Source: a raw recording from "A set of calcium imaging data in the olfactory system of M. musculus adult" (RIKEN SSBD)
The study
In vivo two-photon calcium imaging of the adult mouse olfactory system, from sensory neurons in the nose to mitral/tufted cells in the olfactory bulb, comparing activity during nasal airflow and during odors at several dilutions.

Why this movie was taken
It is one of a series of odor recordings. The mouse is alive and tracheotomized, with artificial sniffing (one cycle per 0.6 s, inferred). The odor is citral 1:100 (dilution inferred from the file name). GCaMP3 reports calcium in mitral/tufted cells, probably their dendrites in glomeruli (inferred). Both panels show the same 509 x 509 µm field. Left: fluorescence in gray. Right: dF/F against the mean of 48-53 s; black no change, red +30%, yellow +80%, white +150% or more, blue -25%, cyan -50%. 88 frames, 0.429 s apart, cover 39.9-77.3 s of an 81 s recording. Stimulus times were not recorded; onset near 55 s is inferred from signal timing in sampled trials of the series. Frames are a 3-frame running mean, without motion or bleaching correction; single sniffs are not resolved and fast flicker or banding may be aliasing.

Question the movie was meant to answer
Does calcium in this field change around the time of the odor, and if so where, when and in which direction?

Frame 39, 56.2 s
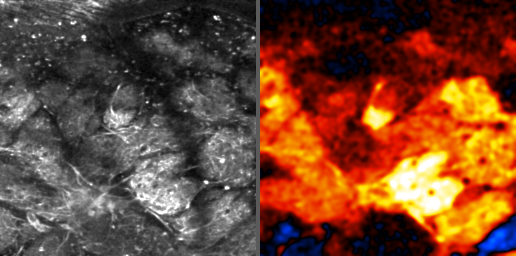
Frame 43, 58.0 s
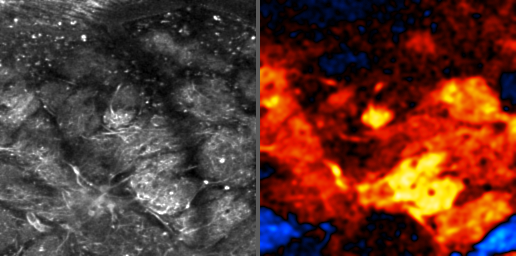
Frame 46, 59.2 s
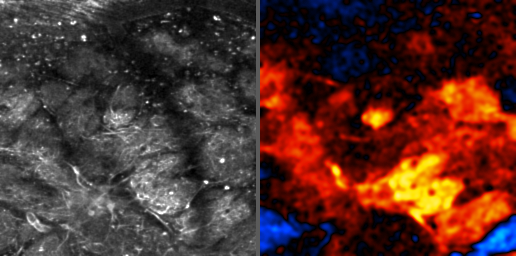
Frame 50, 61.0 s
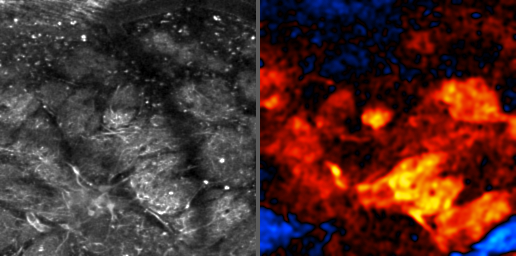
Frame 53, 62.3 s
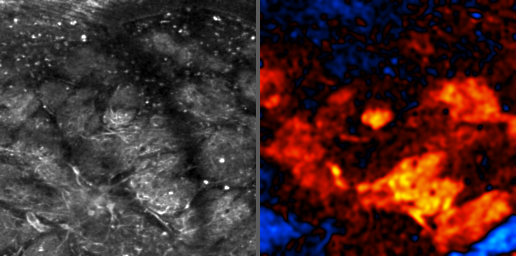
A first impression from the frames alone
A glomerulus weakly suppressed by citral appears to reverse into excitation at odor offset. Frames: a compact low patch appears here from about 56.2 s and remains through about 61 s. The same site is clearly raised at 68.7-69.6 s, then fades by about 72 s. The notes describe the later rise but not the earlier suppression. Inference: the sign reversal suits release from inhibition or intrinsic rebound better than leftover odor drive. A suppressed sensory input that overshoots would look the same.

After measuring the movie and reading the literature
A smell-quieted glomerulus brightens when the smell ends
One processing unit in a mouse's smell center dims slightly while citral is on and brightens clearly for a few seconds as its neighbors' response collapses, in both of two trials, but the movies cannot say what causes the swing.

What the movies cannot test comes first: there is no blank-air trial, second dilution, sensory-axon movie or valve record, so the cause of this event is open. What they show is one glomerulus, in two of two trials, in one field.

Citral excites much of this patch of olfactory bulb, but one rounded glomerulus does the opposite. During odor it dims by 6.2% and 5.0% in the gray panel, where pre-odor averages of equal length stayed within 0.6% of baseline. As a strongly driven neighbor collapses near 67.5-67.8 s, the dim glomerulus reverses, peaking at +31% and +23%. The color panel, scaled differently, gives about -3% and +11 to +14%, so direction and timing are firm and size is not. Two corrections: the dip lasts to about 67 s, not 61 s, and the rise is not over by 72 s.

Processing does not explain it. No pixel in the outline is clipped, a three-frame mean cannot make a ten-second dip, in-plane drift would change the region by 0.1%, and bleaching runs the wrong way. About 90% of its pixels both dip and rise. Scattered light would brighten it during odor. Some results are less kind: the surround shares about half the rise, the outline was drawn after seeing the response, and an unaligned grid of 45 identical outlines finds no site with both signs, because it splits this glomerulus and dilutes the dip. Out-of-plane movement and blood absorption were not measured.

The first reader preferred release from inhibition or rebound over leftover odor. If rebound scaled with suppression, the most suppressed areas should overshoot most. Of 14 outlined areas, three dip, six rise and only this one does both; the two deeper dips barely overshoot, and the largest riser never visibly dips. Hidden dips under scattered light remain possible, and two deep dips may lie in another layer, so rebound is weakened for the field and not excluded for this glomerulus. Falling odor concentration could excite a glomerulus silenced at full strength, though no excitation appeared as odor arrived. An airflow step is also open, and so is a sensory input that is suppressed and overshoots.

Offset activity in the bulb is known. The nearest paper, PMC13066794, reports anticorrelated onset and offset patterns in mouse mitral/tufted glomeruli; juxtaglomerular cells also have OFF responses (PMC3578271). The source paper was not retrievable. What is left as new is small: one glomerulus followed through both signs, and a hint that dip and rise are separable. The observation stands as a new case of a known kind; the mechanism is undecided.

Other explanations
(1) Falling-concentration drive, about 25%: a sensitive glomerulus silenced at 1:100 and excited as odor washes out. For: the rise decays over seconds; 5 of 6 rising ROIs never dip. Against: no excitation as concentration climbed (target about 0 at 55.4-56.2 s in both trials), though onset may be too fast for a 3-frame mean. Untested: needs a dilution series.
(2) Shared network or airflow change at offset, about 20%: loss of broad inhibition, or a valve flow step acting on airflow-sensitive inputs. For: 6 of 14 ROIs and 80 of 307 tiles rise in both trials. Against: the rest do not, and some fall below baseline (right160 -0.15/-0.18, center140 -0.09/-0.08), so it is not uniform. Untested: needs blank air.
(3) Optical, hemodynamic or out-of-plane effect, about 7%: the vessel ROI swings +1.6 then -0.16, showing light contamination of dark areas, and the ring shares half the rise. Against: scattered light would brighten the target during odor, the opposite of what is seen. Blood absorption was not measured and could add a few percent of dimming.
(4) In-plane motion, bleaching, clipping or two different glomeruli, about 3%: contradicted by checks.
Input versus inhibition inside the main reading: PMC8059884 reports suppressed M/T calcium nearly always accompanied by suppressed glutamate, yet in anesthetized mice suppressive components were more frequent in calcium (1.8%) than in glutamate (0.7%).

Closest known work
Nearest: PMC13066794 (opened by passages; iScience 2026): mouse M/T dendritic glomerular GCaMP6f; distinct glomerular populations respond at onset and offset, and ON and OFF vectors are anticorrelated (median angle 123.8 degrees). Same: M/T glomeruli, offset responses, inversion, seconds long. Differs: other odors in mice, 5 s pulses, GCaMP6f, population statistic. The explicit statement that suppressed cells become activated after offset, in the passages read, concerns locust neurons. Left as new: only one glomerulus traced through both signs in two citral trials with artificial sniffing, and a hint that dip and rise are separable.
PMC3578271 (opened by passages): OFF calcium responses in mouse juxtaglomerular neurons, verified with three stimulus durations. Differs: interneuron cell bodies.
PMC6397952 (opened by passages): some M/T cells respond to concentration decrements. Differs: spikes per sniff.
PMC8059884 (opened by passages): suppressed M/T calcium mostly with suppressed glutamate; no offset overshoot in the passages read.
PMC3610170 (opened by passages): in awake mice apparent offset responses can come from sniff bursts; unlikely here if sniffing is artificial (inferred).
PMC11908152 (opened; abstract): monotonic and non-monotonic concentration responses in M/T glomeruli; no match for offset or rebound.
PMC7335155 (opened by passages): inhibitory sensory-neuron responses are detectable in glomeruli; no offset result in the passages read.

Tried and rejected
Two neighboring glomeruli taken for one: rejected. In-plane drift: rejected. Bleaching: rejected, pre-odor trend upward. Clipping: none in the ROI. Bright puncta: rejected by the median. Chance: 0 of 45 grid placements reach either threshold in both trials before odor.
Results against or neutral: 0 of 45 grid placements show dip plus rise after odor, because the unaligned grid splits the target. Deeper dip giving larger rise: not supported among 24 dipping tiles (rho 0.22, p 0.29) or 14 ROIs (rho -0.002, p 0.99). Over all 307 tiles ON and OFF are weakly anticorrelated (rho -0.16), the direction PMC13066794 predicts, but tiles are not independent. Within the target, deeper-dipping pixels do not rise more (r 0.35, 0.23 between the signed maps), but both share one baseline. The ring shares about half of the rise. The dip map inside the target repeats only moderately across trials (r 0.34; rise 0.57). Gap and vessel ROIs were not used as neural controls because they fill with out-of-focus light.

